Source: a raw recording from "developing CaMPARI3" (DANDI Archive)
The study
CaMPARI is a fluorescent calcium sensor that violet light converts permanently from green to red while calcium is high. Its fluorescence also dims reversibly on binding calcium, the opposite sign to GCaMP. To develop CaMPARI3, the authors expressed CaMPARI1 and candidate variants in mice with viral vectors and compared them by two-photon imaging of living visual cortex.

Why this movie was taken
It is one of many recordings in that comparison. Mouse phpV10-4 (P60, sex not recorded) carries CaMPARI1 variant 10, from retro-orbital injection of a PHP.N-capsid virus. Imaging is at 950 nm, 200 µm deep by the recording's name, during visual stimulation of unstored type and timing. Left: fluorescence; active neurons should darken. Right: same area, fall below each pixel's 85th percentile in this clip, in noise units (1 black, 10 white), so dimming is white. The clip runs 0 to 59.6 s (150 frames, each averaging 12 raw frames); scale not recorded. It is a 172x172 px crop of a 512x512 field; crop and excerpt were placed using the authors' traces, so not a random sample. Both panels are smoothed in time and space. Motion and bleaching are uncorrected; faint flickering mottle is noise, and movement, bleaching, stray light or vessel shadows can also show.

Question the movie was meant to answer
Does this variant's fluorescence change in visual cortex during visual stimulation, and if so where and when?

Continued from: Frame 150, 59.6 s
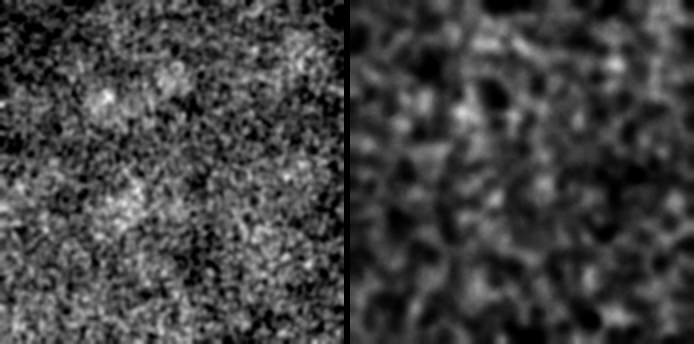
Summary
Cortical cells here express CaMPARI1 variant 10, whose fluorophore dims when calcium-loaded calmodulin grips its partner peptide and recovers as calcium is pumped out. Four or so probable somata stand out from neuropil. The tissue's fluorescence alternates between about 4 s low and 4 s high, with falls near 8.4, 16.0, 24.4, 32.8, 40.4, 48.0 and 56.4 s, and recoveries near 4.0, 12.0, 20.4, 28.0, 36.4, 44.4 and 52.0 s. Each fall is about 1% of the recorded level. The first recovery, at 12.4 s, is the most complete; the seventh low phase is unfinished at the end.

A slow fade runs beneath this: the bright phases lose about 4% of the recorded level between 6 and 54 s. Bright structures fade most, as bleaching of the sensor would give, and the fade, together with the seventh low phase, makes the dimming map strongest at the end. No soma dims beyond what noise gives elsewhere in the field. The smaller upper soma dips near 40 and 58 s, and the bright upper soma dims on one side from 54.8 s, but neither is convincing.

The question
The movie answers this only partly. Fluorescence does change, across the whole field at once, every 8 s. That timing fits a stimulus cycle: a published CaMPARI protocol used 4 s gratings followed by 4 or 8 s of grey (PMC9871923), although the times for this recording are not stored. Whether neurons cause the change is doubtful. Somata, neuropil and the darkest areas fall by the same absolute amount, within error, and contrast between bright and dark structures does not follow the cycle. Calcium in the imaged sensor should dim bright places most. An even change in background light, such as light from the display, fits better; that protocol filtered its monitor to limit such light. A weak, diffuse neuropil response is not excluded, especially as some recoveries are gradual. No somatic response is shown. In a recording of the same variant from another mouse (140 µm deep), one cell dims across its whole body by nearly a fifth and recovers, so an event of that kind is easy to see when it occurs.

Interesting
1. The shared change is strikingly periodic, at about 8 s, which argues against vasomotion or spontaneous activity as the timer. Confidence is high in the rhythm and moderate that it follows the stimulus. A recording 180 µm deep in the same mouse shows a similar rhythm, again evenly across bright and dark structures; four recordings from other mice show no clear one. Recording with the laser off and the display running would test for stray light directly.

2. The dark gap below the largest soma persists and sometimes elongates. It may be a capillary, or an unlabelled cell, crossing the focal plane. Confidence is low to moderate. A labelled plasma dye and a short z-stack would identify it.

3. The largest soma intermittently shows a bright rim around a dimmer centre (38.4 s, for example), probably sensor in cytoplasm around a nucleus. Confidence is moderate, because noise and focus alter it. A nuclear marker would test this. Averaging the rim over many cycles, after subtracting the surrounding tissue, could reveal small somatic responses hidden by the shared change.

